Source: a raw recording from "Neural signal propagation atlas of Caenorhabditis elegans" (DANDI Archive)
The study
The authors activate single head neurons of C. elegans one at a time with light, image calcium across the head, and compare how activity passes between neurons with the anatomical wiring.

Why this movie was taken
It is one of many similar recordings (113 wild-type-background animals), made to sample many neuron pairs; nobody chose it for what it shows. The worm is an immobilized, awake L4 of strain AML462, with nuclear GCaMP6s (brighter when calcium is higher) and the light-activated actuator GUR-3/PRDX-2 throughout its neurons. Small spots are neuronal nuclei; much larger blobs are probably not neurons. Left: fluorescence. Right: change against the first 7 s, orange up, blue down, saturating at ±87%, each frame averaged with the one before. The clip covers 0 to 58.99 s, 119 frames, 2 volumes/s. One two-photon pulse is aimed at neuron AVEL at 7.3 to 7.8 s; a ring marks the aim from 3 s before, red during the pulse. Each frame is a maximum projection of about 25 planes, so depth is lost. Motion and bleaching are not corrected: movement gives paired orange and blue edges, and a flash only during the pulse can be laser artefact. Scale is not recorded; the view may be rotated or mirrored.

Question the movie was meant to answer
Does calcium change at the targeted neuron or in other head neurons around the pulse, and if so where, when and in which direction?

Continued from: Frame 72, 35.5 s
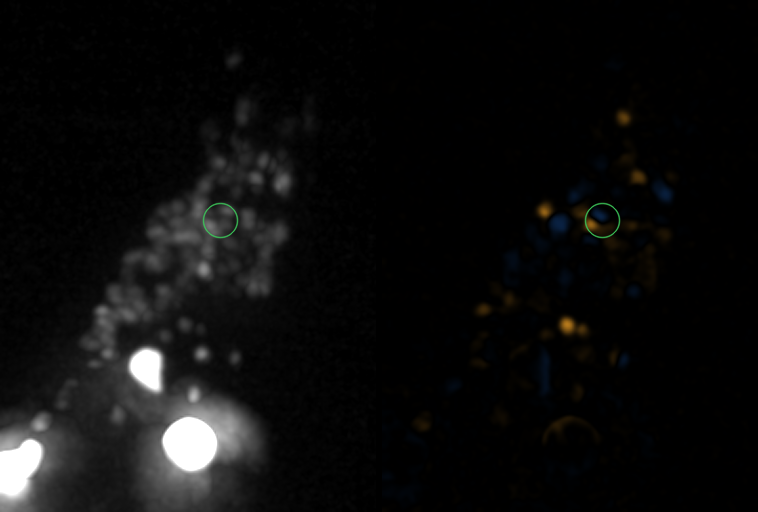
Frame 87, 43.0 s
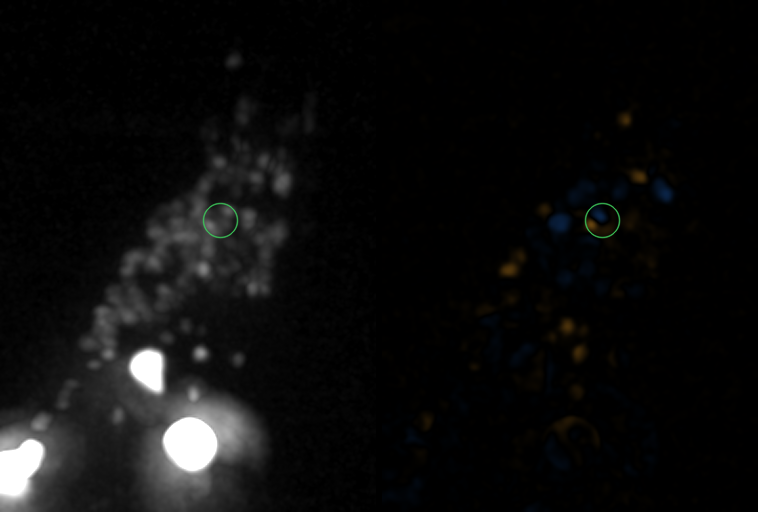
A neuron along the edge of the posterior ganglia begins a new calcium rise. Its nucleus emerges above baseline at about 40 s, and by 43 s is up by about three quarters and still strengthening, without a dim partner. A fainter increase of about a quarter joins beside it. Nuclei there hardly move, so refocusing is unlikely. Coming more than 30 s after the pulse, and well apart from the earlier cluster of rises, it more probably reflects spontaneous activity than signalling from AVEL.

The second small posterior neuron meanwhile continues toward baseline, to about twice its starting level, which fits calcium clearance. The slow riser some distance from AVEL falls to less than one and a half times its own, and the more anterior nuclei keep fading.

The two dimmed nuclei, beside the slow riser and in the anterior ganglia, reach their lowest levels, 40 to 50% down, whereas the typical nucleus has lost only about 5% since the start. Bleaching is thus a small part, and a lasting drop in calcium in these neurons is more likely. AVEL retains its dim spot, and the crescent nucleus has lost about half of its increase.

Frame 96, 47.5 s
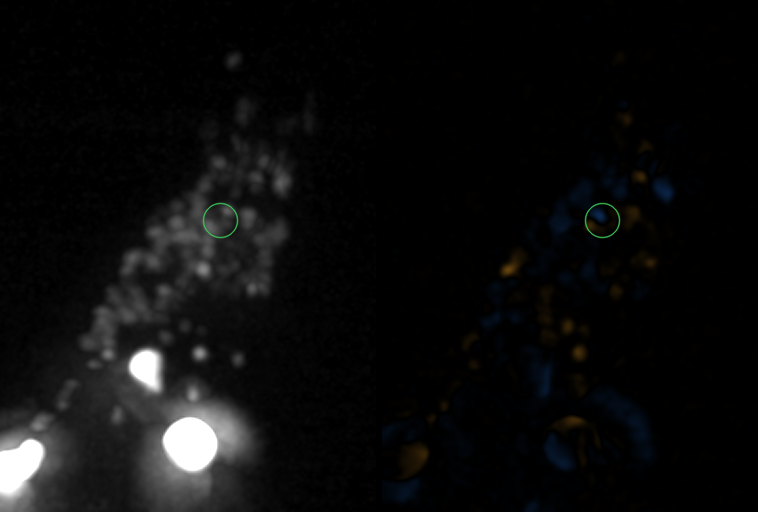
The neuron along the edge of the posterior ganglia has reached the top of its calcium rise. Its nucleus peaks near 45 s at nearly twice its starting level, then eases to about one and a half times by 47.5 s. A climb over 5 s followed by a slower decline fits sustained activity reported by nuclear GCaMP6s. At the end its change signal stretches toward the neighbour that had joined it.

Another neuron changes direction. The nucleus beside the slow riser, about 40% down until 43 s, has begun to recover, to about a quarter below its starting level by 47.0 s. Bleached reporter would not return like this, so its long dip was probably a real fall in calcium now lifting. The second small posterior neuron keeps a modest excess as it clears.

The glow beside the large posterior body rises at 45.0 s and is weaker by 47.5 s, with faint increases and dips through the ganglia. Slight movement, perhaps partly in depth, probably explains those, since neurons and probably non-neuronal bodies change together. AVEL still has its dim spot, and the crescent nucleus is fading, 40 s after the pulse.

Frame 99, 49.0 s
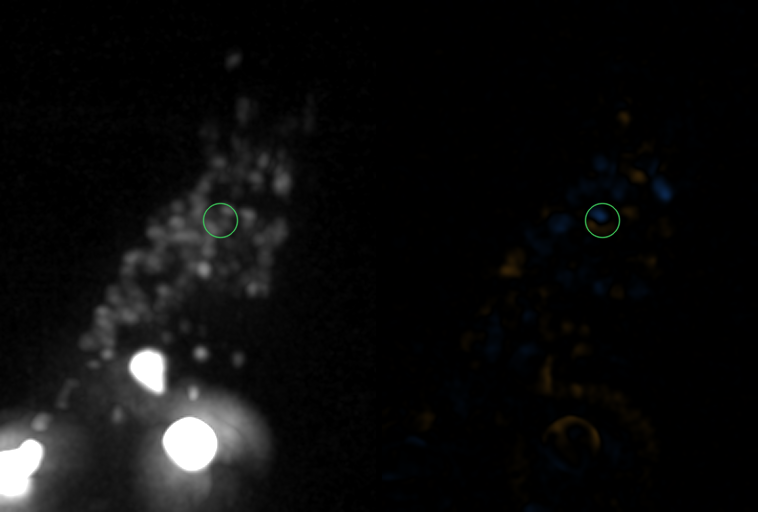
The neuron along the edge of the posterior ganglia is easing after its calcium peak. Its excess has roughly halved since 45 s, to about 45%, and is spread over it and the neighbour that rose with it. The decline continues through the small tissue shift of these 1.5 s, which still favours calcium.

The second small posterior neuron drops at 48.0 to 48.5 s and partly returns at 49.0 s, with its nucleus hardly moving. A loss and return that quick is sampling or focus, laid over slow clearance toward baseline.

The glow beside the large posterior body recovers by 48.0 s, and the faint increases posterior to AVEL that appeared at 47.5 s largely fade. Slight movement, perhaps partly in depth, explains these brief changes; the nuclei shift by only a few hundredths of a nuclear width. The neuron beside the slow riser keeps recovering, to about 20% below its starting level.

AVEL retains its dim spot, and the crescent nucleus is still raised by about a third.

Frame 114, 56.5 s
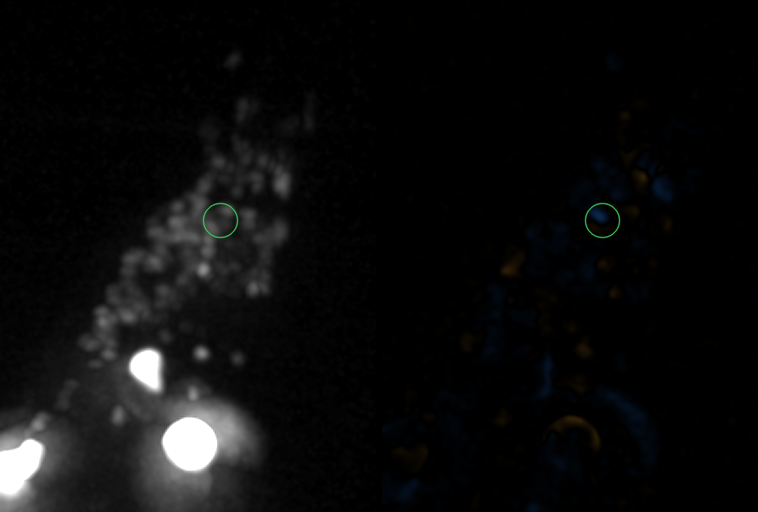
Most of the neurons that changed after the pulse are now close to their starting levels. The neuron along the edge of the posterior ganglia continues to ease unevenly, to an excess of about a third, with a low reading of about 12% at 55.0 s that does not last. Its slow fall from the 45 s peak is that of a calcium event ending. The second small posterior neuron is at baseline.

The neuron beside the slow riser, which was about 40% down, has recovered to within about 10% of its starting level. Bleaching cannot recover in this way, so the long dip was probably suppressed calcium. The anterior neuron regains a weak excess, up to about half at 51 s and smaller afterward, in place; it may be a second, much smaller calcium rise, though one overlapping a crowded group.

The glow beside the large posterior body fluctuates by a few percent without a trend, and nuclei hardly move, so this is at most a faint tremor of the tissue, partly confounded with how successive volumes sample depth.

AVEL's dim spot persists at about half its starting level, while the crescent nucleus is nearly back to where it began. The dim spot thus outlasts the activity around it, which favours lasting loss of reporter.

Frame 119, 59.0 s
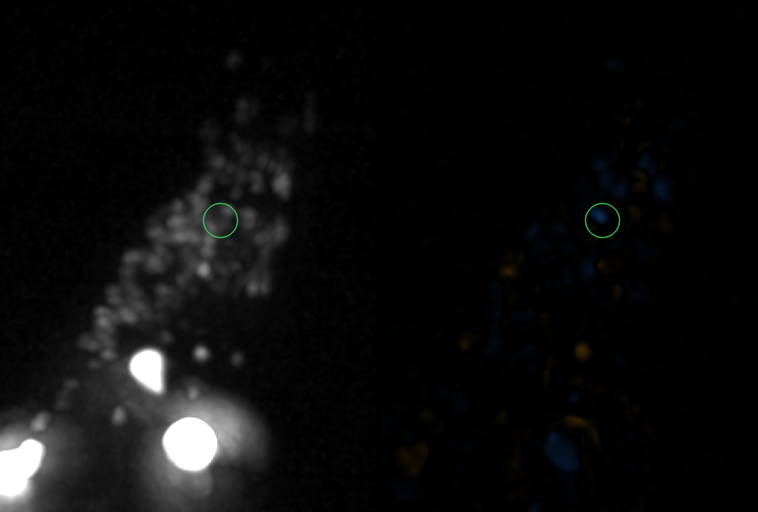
The network is quiet again as the recording ends, with no new strong calcium event. The neuron along the edge of the posterior ganglia keeps a small, variable excess. The weak, compact increase among the small posterior nuclei lies on the brightest of them, raised by about a third, not on the second small posterior neuron, which is at baseline. Refocusing or a small calcium rise could explain it. Anterior nuclei remain up to about a quarter dim, more than the typical loss of about 7%, so bleaching alone does not account for all of them. The glow beside the large body changes only slightly.

AVEL ends with its dim spot at about half its starting level and no rise at the aim centre. Because the loss was present as soon as the flash ended and never recovered, bleached reporter is the likeliest cause, which also means a modest AVEL response could have been hidden.

The best candidates for a response to the pulse are the small posterior neuron that jumped at 8.5 s and the neurons anterior and just posterior to AVEL that rose from about 9 s. The nucleus at the ring's edge that doubled by 18 s may be AVEL or a neighbour. One pulse cannot separate signal spread, stray light and spontaneous timing.

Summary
Head neurons exchange signals through synapses, gap junctions and diffusible transmitters. AVE, a premotor interneuron, helps drive backward movement. The pulse should activate GUR-3/PRDX-2 and depolarize AVEL, and nuclear GCaMP6s reports calcium with a lag. The network was quiet before the pulse. At 7.5 s the aim point flashed, but the flash was gone by 8.0 s, so it was mostly laser-excited light. A dim spot, about 40% down at once and about half by the end, then stayed there.

A staggered series of calcium changes followed. A small posterior neuron jumped at 8.5 s, peaked near 9.5 s at about seven times its starting level and was back at baseline by 24 s. Neurons anterior and just posterior to AVEL rose from about 9 s, peaked near 12 s and declined by 24 s and beyond. Slower neurons then climbed: a more anterior one from 13 s, a second small posterior one from 11.5 s to 27 s, one some distance from AVEL, and a nucleus at the edge of the aim ring. At least two neurons fell by 40 to 50%, and one of them recovered almost fully by 55 s. A neuron at the edge of the posterior ganglia rose from 40 s and peaked near 45 s. The posterior tissue deformed from 8.5 to 12 s; after 20 s, nuclei moved only a few hundredths of a nuclear width.

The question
This movie answers it partly. Calcium does change in other head neurons after the pulse, mostly upward: first the small posterior neuron (8.5 to 10.5 s), then the neurons anterior and posterior to AVEL (9.5 to 13.5 s), then slower ones (13 to 35 s). Of ten marked rises, nine centred between 6 and 18 s and one near 40 s, so timing links most of them to the pulse. It does not show that AVEL caused them: every neuron carries the actuator, so stray light could act directly, and a spontaneous episode could coincide. At the aim centre there is no rise, only the lasting dim spot (8.0, 13.5, 35.5, 59.0 s). A nucleus at the ring's edge, less than two nuclear widths away, doubled by 18 to 24 s and faded by 55 s. In several other recordings of this dataset the targeted nucleus climbs over several seconds in a similar way, so this could be AVEL or a neighbour.

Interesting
First, the small posterior neuron rises about fivefold within 1.5 s of pulse onset, then decays in place over about 10 s. The tissue twitched at the same moment, but the nucleus stayed bright after recoil and faded smoothly. I am fairly confident it is calcium, but not of the route. Identify the cell, repeat the AVEL pulse, aim sham pulses beside AVEL, and block AVE's transmission.

Second, neurons are recruited in order over about 10 s, and others are suppressed and recover. That is slow for direct synapses and suggests multi-step recruitment, a slow modulator or a change of network state. Confidence in the calcium changes is good; in the cause, low. Compare repeated pulses with long unstimulated recordings, and with animals lacking dense-core vesicle release.

Third, the dim spot at the aim appears as soon as the flash ends and never recovers, while neighbouring nuclei hardly move. Bleached or damaged reporter is likelier than inhibition of AVEL. At the other targets I compared, no such lasting loss appeared. Repeat the pulse with a calcium-insensitive nuclear marker, and in animals lacking the actuator.

